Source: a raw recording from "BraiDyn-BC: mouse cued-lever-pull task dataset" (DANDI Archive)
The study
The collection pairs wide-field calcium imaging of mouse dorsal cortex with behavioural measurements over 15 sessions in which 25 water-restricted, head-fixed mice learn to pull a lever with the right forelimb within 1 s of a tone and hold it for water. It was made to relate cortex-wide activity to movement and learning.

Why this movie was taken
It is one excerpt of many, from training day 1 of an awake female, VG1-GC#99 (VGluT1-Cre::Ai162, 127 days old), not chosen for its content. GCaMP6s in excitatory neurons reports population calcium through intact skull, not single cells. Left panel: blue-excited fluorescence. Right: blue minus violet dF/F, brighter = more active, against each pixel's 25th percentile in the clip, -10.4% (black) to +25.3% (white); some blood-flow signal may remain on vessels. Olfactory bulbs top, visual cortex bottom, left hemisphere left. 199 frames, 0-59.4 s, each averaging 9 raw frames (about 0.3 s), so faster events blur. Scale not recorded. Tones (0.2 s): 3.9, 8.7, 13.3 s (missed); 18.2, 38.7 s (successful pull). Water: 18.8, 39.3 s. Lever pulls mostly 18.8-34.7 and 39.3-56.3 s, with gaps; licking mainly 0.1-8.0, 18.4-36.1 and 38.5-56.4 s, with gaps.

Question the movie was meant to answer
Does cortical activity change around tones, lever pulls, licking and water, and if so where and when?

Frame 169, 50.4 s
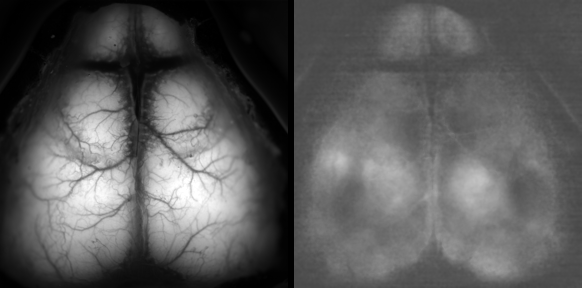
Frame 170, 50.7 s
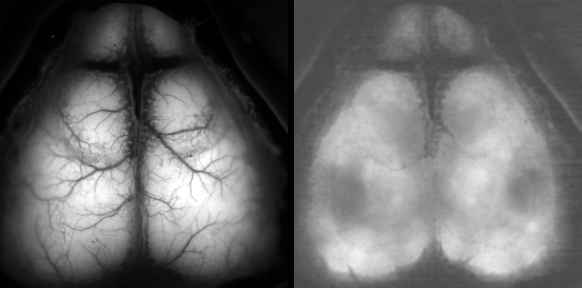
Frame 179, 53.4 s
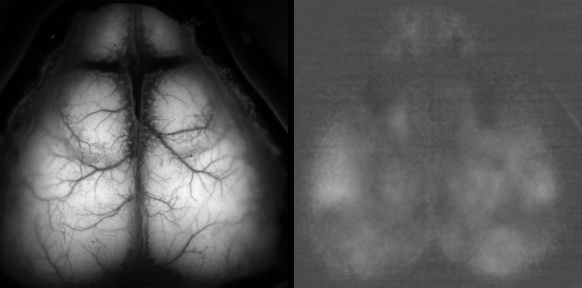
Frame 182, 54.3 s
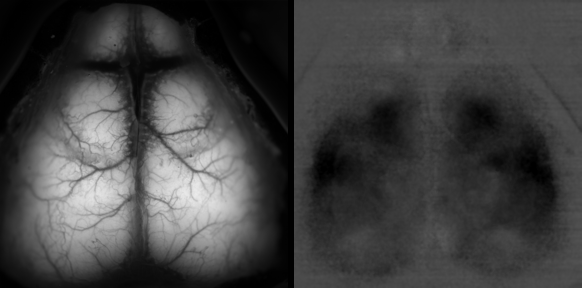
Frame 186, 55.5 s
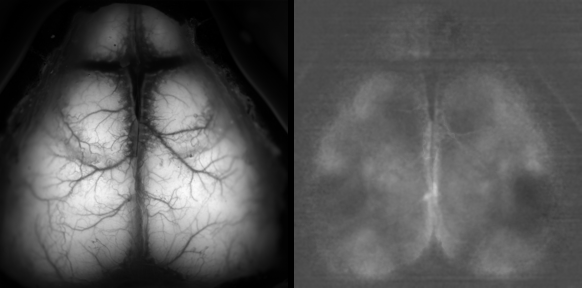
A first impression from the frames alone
Probable barrel cortex stays quiet during broad activation, then becomes the most active area as licking stops. A sharply bounded quiet island persists on both sides at 50.4, 50.7 and 52.5 s while neighbouring limb, mouth and visual areas are strongly active. By 53.4 s the ranking reverses and lateral cortex is brightest, about 0.4 s after the last lick. A similar reversal is noted at 4.5 s and partly at 34.8-35.1 s. Movement-related suppression with release is one explanation (whisking lowers firing in many barrel neurons in other mice); whisking after licking is another. That the island stays low while its surroundings change argues against a uniform optical effect.

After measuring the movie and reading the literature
Whisker cortex sits out broad cortical surges
The probable whisker-sensing area lagged behind the rest of the cortex in all six of this clip's broad activity surges and sometimes flashed briefly by itself or with a frontal area, but it did not reliably light up when licking stopped.

No whisker movement is recorded in the clip, so cause and area identity are inferred. What is seen is this.

From 50.7 to 52.8 s most of dorsal cortex brightens while a lateral posterior patch on each side stays dark. It was not flat: about 8.5% dF/F at 50.7 s, then 1.7% (left) and -0.8% (right) by 51.9 s, while the cortex mean peaked near 16%. At 53.4 s the zone was the brightest place on the left and near-brightest on the right, for one 0.3 s frame. Blue fluorescence alone shows both, and image shift was at most 0.06 pixel. Dark and bright patches overlap by only about half, and the dark one wanders. Averaging nine raw frames could hide the true order and length of events, and this is one minute of one session.

The link to the end of licking does not hold. The deepest island began in a lick gap, in the most vigorous movement bin. Across nine lick ends contrast rose 4 times and fell 5 times (mean -0.3%, p 0.62); among six isolated ends 3 rose (p 0.36); none of four other movies shows a rise. The same alignment finds the known cortical rise at lick onset, but small numbers could hide a weak effect.

Two patterns fit better. First, the patch lagged in 6 of 6 broad surges in this movie. The movie-maker's damping of dim pixels could exaggerate this, since slope rises with brightness, yet only 1-3% of equally bright patches lag more. It is clear in one other mouse, mild in this mouse on day 7, and absent at rest and in a third mouse. Other areas, including medial frontal cortex, lag too. Second, brief bilateral flashes coincide with a medial frontal rise in 6 of 11 cases here, 15 of 18 and 10 of 14 in this mouse's other movies, all above chance; 5 of 11 here do not, and no flashes were detected in the two other mice. Coupling is 0.77, or 0.62 without the five largest flashes; limb and visual spots go the other way. I infer a whisker S1-wM1 network, possibly whisking.

Published recordings already tie barrel cortex to whisking, running and lick onset; PMC10860602, the nearest opened, cautions that wM1 need not drive barrel cortex, and PMC6565743 found increases with running. The source paper validates barrel location and aligns activity to lever pulls; no lick-end or whisking analysis was found. What remains is a modest relative dropout of probable whisker cortex in movement surges, strong in 2 of 5 movies. Whisker tracking from the deposited face videos would settle it.

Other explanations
Release at lick offset (first reader). Post-minus-pre contrast, 9 bout ends: 3 up, 6 down (2.5, -2.0, -4.6, -5.4, 3.9, -2.4, -6.5, 8.6, 3.3: 4 up, 5 down on exact count), mean -0.30, p 0.62; two other masks and windows p 0.51-0.74. Only isolated ends (no lick for >1.2 s): 3 of 6 up, mean +0.88, p 0.36, which leans the predicted way but is not distinguishable from chance. Other movies p 0.82, 0.98, 0.93, 0.28; isolated ends 1/4, 2/9, 3/8, 3/6 up. Positive control: the rest of cortex rises at lick onset (main p 0.028; day 7 p 0.000). A small or whisking-dependent effect is not excluded. About 0.15.
Whisking lowers barrel activity and so makes the island: cannot be run without whisker tracking. 0.15.
Dim-edge damping in the made movie: slope does rise with brightness (r 0.53), so damping or edge signal loss contributes in principle, but brightness-matched disks still exceed the patch in main. As sole cause 0.1.
Blood-flow residue: blue alone agrees. 0.05. Motion or focus: shift <=0.06 px. 0.02.
Missed-tone response: 4.5, 9.3, 14.4 s follow the three missed tones by 0.6-1.1 s (3 of 3, noticed afterwards), not 53.4 s.
Patch is auditory or lateral parietal: not mapped here. 0.15.

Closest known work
Nearest: PMC10860602 (opened, passages): spontaneous whisking in air changes firing in a subset of wS1 neurons and depolarises them, driven mainly by thalamus and wS2, not wM1. Same: whisker S1 changes in awake head-fixed mice outside touch. Differs: electrophysiology, no wide-field, no lick end. It warns against reading barrel-wM1 correlation as wM1 drive.
PMC10263341 (opened, passages): excitatory barrel neurons depolarise at whisking onset; only VIP firing rises significantly. Single cells.
PMC6565743 (opened, passages): barrel L2/3 and L5 rise in running plus whisking, few cells with whisking alone; a result against a general movement-related dip, though in running mice.
PMC4915810 (opened, passages): S2-projecting barrel neurons depolarise at spontaneous lick onset in trained mice, little in naive mice. Lick onset, single cells.
PMC7332290 (opened, passages): wide-field lick task; rewarded trials activate midline and lateral barrel areas after a vibration cue. No lick-end analysis seen.
PMC8285666 (opened, passages): wide-field whisker-to-lick task; suppression in orofacial, not barrel, cortex; delay activity largely movement.
PMC7665803 (opened, search words not matched; abstract only): L5 barrel output in whisking.
PMC12307678: source (opened).
Left as new: only the relative dropout of a probable barrel patch during wide-field movement surges, shown in single clips.

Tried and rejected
Motion, violet subtraction and saturation as causes. Lick-end alignment with three masks, three windows and isolated ends only: no effect.
AGAINST my reading: patch slope is ordinary at rest in the same mouse (0.95; 27% of disks lower) and on day 7 only mildly low (0.85/0.91; 12-35% of matched disks lower); in rec_16130915 it is asymmetric (0.60/1.33). In rec_16131131 contrast is higher in licking (+4.8 versus -1.2), opposite to the task movies, and rises at lick onset (p 0.011), so licking does not always lower it. Barrel-wM1 coupling in other mice is 0.31 and 0.12 with no flashes detected; ROIs were not landmark-aligned there. 5 of 11 main flashes lack a frontal rise. The frontal spot was chosen by looking at the main movie, so only the other same-mouse movies test it independently. Contrast subtracts the rest, which alone makes any low-slope area look quiet in surges; the brightness-matched slope test was added for that. Medial frontal and other low-slope areas also lag, so the lag is not unique to the patch.
One run stopped on a print error and was rerun.

